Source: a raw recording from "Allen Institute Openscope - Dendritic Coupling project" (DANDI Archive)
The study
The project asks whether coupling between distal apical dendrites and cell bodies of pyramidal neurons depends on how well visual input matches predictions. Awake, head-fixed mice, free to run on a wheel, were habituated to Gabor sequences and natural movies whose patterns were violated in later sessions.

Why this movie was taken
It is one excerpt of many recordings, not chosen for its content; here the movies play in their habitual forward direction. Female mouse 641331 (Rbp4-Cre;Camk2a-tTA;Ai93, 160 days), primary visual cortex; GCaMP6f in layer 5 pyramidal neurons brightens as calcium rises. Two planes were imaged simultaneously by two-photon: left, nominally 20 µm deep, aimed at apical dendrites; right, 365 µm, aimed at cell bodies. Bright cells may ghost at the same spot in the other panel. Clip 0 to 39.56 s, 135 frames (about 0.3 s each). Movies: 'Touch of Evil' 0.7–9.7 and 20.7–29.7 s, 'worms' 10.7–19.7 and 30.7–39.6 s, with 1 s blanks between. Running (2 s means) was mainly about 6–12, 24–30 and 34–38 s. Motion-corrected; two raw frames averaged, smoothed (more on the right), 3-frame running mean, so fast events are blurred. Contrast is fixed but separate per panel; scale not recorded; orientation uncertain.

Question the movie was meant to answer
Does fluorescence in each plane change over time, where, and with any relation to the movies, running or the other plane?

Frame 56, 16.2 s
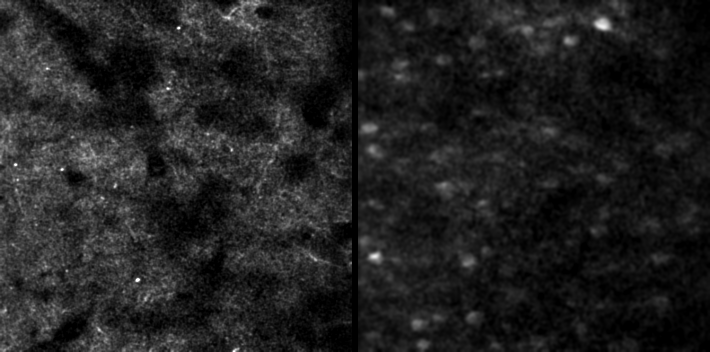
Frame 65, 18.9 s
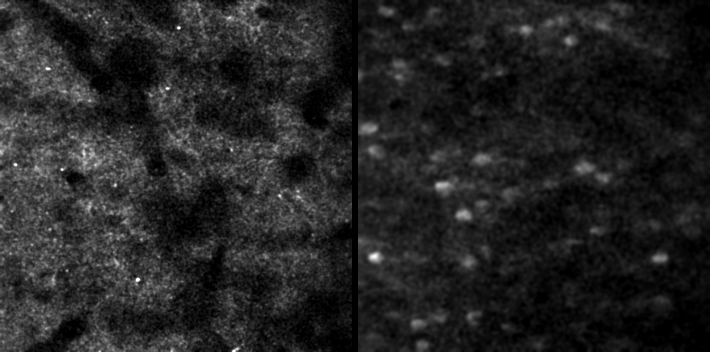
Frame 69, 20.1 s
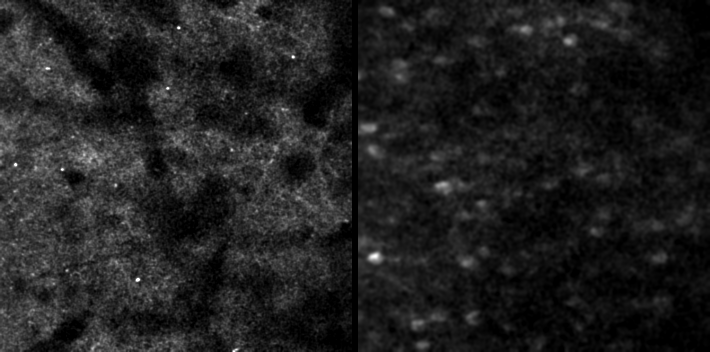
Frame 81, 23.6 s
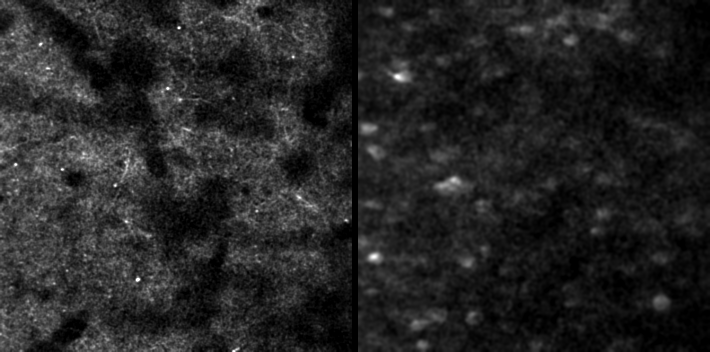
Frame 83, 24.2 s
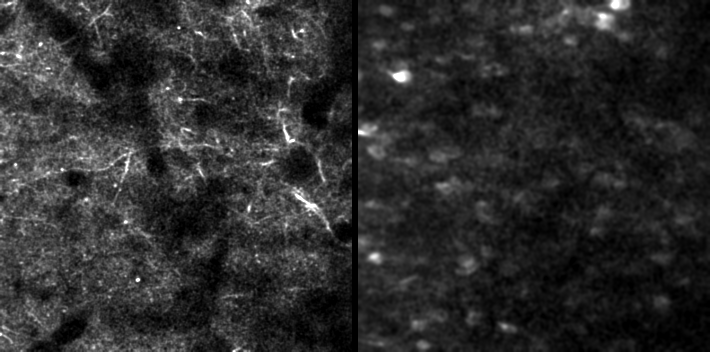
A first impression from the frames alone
An upper tuft branch appears to return at the same film moment while the soma that accompanied it stays quiet and a neighbouring soma fires. Seen: at 15.6-16.2 s an upper branched tuft process and the top soma that flared at 5.0 and 13.3 s are lit together. One film cycle later, around 36.0 s, a branched process in the same upper region is lit, but the bright top soma is displaced toward the corner and matches the position of one active at 10.0 s. The first soma is not bright. The notes record the pairing and the later soma separately but do not use the repeat as a test of parentage. Inference: either the branch never belonged to the first soma, or it can be film-driven with and without strong somatic firing. The top of the field holds at least three closely spaced somata, so one may have been mistaken for another. The branch could also be a different one in the same area.

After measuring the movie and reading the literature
Dendrite branch repeats with film; assumed soma doesn't
One thin dendrite segment in one mouse's visual cortex lit up about 5 seconds into both of two showings of a film, but the cell body first paired with it was active in only one of them, so that pairing was probably coincidence; two showings cannot prove that the film was the cause.

Two decisive tests, tracing the trunk and averaging every film repeat, cannot be run on this clip. What follows rests on two showings, one branch and one mouse.

The first reader suspected that a branch and a cell body paired at 15.6-16.2 s came apart one film cycle later. The pixels bear this out. A thin process near the top of the shallow plane lights in 2 of 2 'worms' showings, at frames 54-56 and 123-125. The maps match unshifted (r 0.65, at most 0.21 for other bright events there), and masks from either event detect the other. Half-rises are 4.85 and 5.15 s into the film. But a fork is lit only the first time and a hook only the second, so two crossing processes remain possible.

Soma A accompanies the branch in 1 of 2 showings: z 7.5, then -0.3. The soma lit at 36 s is C, which is silent in the first showing and starts about 0.6 s before the branch in the second. At A's strong events at 5.0 and 24.8 s the branch is dark; the 13 s event is obscured. Crosstalk appears only as soft, displaced blobs, and the image did not move. Averaging blurs timing below 0.3 s but cannot link events 20 s apart.

Is this a dendrite escaping its soma? Probably not. That reading needs A to be the parent, and the evidence was one coincidence. In sparsely labelled V1 layer 5 neurons nearly every tuft event is visible in the soma (PMC6974354). The simpler inference is that A was never the parent.

Film drive is plausible but unproven. Twelve shallow sites are active in both windows, far more than in unrelated windows, and the two 'Touch of Evil' showings align exactly in both planes. Running was absent the first time and strong the second. Against it, the shallow 'worms' alignment drops from rank 2/29 to 6/19 once this moment is removed, shallow alignment is exact in 0 of 5 comparisons in two other film movies (deep 3 of 5), and a Gabor control also reaches rank 2. Film-timed, unreliable episodes are known for V1 neurons (PMC8397750).

A dim deep site at x192, y131 is active at just these two moments. It was the best of 127, with about one such match expected by chance, so it is only a lead.

The observation is sound. Its first alternative, wrong parent, is favoured. Silence of the true parent is not shown, and the mechanism is untested.

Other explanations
1. Two processes sharing or crossing one short segment. About 20%. For: fork only in event 1, hook only in event 2. Against: unshifted match, cross-detecting masks, upper end lit in both. 
2. A is the parent and the branch can be active without it. About 8%. For: half-rises 4.68 (A) and 4.85 s (D2). Against: D2 absent at A's 5.0 and 24.8 s events; published V1 layer 5 tuft events are nearly always visible in the soma.
3. C is the parent. Below 5%: silent at 15.9 s; the D2 map is absent at C's 10.0 s event; C leads by about 0.6 s. D2-C correlation is 0.50 (for), D2-A 0.16.
4. Chance phase match or running/arousal rather than film. About 40-45%. For: see AGAINST above; running 49 cm/s at 34-36 s. Against running as sole cause: 0 at 14-18 s; against chance: many shallow sites recur together.
5. Cross-plane ghost, motion, averaging or display. Below 3%. Two-frame averaging plus a 3-frame mean can blur separate events together and hide sub-0.3 s order, but cannot link events 20 s apart or produce a sharp branch. Excerpting leaves only two showings, which is the main limit. 
6. The dim deep site at x192, y131 is the parent. About 12%; see novel case. (Rivals 1, 4 and 6 can overlap with the main explanation.)

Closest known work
PMC6974354 (opened at passages), the nearest: V1 layer 5, awake mice, sparse labelling. Almost all tuft events are visible in the soma, about 40% of somatic events attenuate towards the tuft, sibling branches correlate at r 0.92, branch-specific activity is rare. Same cell type and area. Different: known parentage, no repeated natural film. It predicts that A is not the parent, and it already covers soma events without tuft events.
PMC8397750 (opened at passages): V1 neurons respond to repeated natural movies in sparse, well-timed but stochastic episodes. Same: film-timed, unreliable activity. Different: no simultaneous tuft plane in the passages read.
PMC10860604 (opened at passages) and PMC10192216 (opened at passages): same programme, earlier data; no same-neuron pairing.
PMC13537764 (not opened; abstract only): frontal layer 5 tufts and somata differ; not V1 or films.
Left as new: only the single recurrence of one unparented tuft segment.

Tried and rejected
Taking the dim deep site as likely parent: rejected after 1 of 127 observed against 0.94 expected. In 27 of 60 window pairs 20 s apart some deep site exceeds z 7 in both, and in 20 that site was otherwise quiet. Deep-plane recurrence is not special to the D2 moment: 3 sites there, also 3 at 24.8 s. Reading the lag test in other movies as shallow film-locking: weakened by the circular-shift ranks. D2 mask rises at 9.2 and 13 s: other processes. A straight-line core mask placed event 1 poorly, replaced by cross-validated masks. Early-late frame correlation within an event (0.28-0.33) lies below the across-event value (0.44-0.61), so is no noise ceiling.

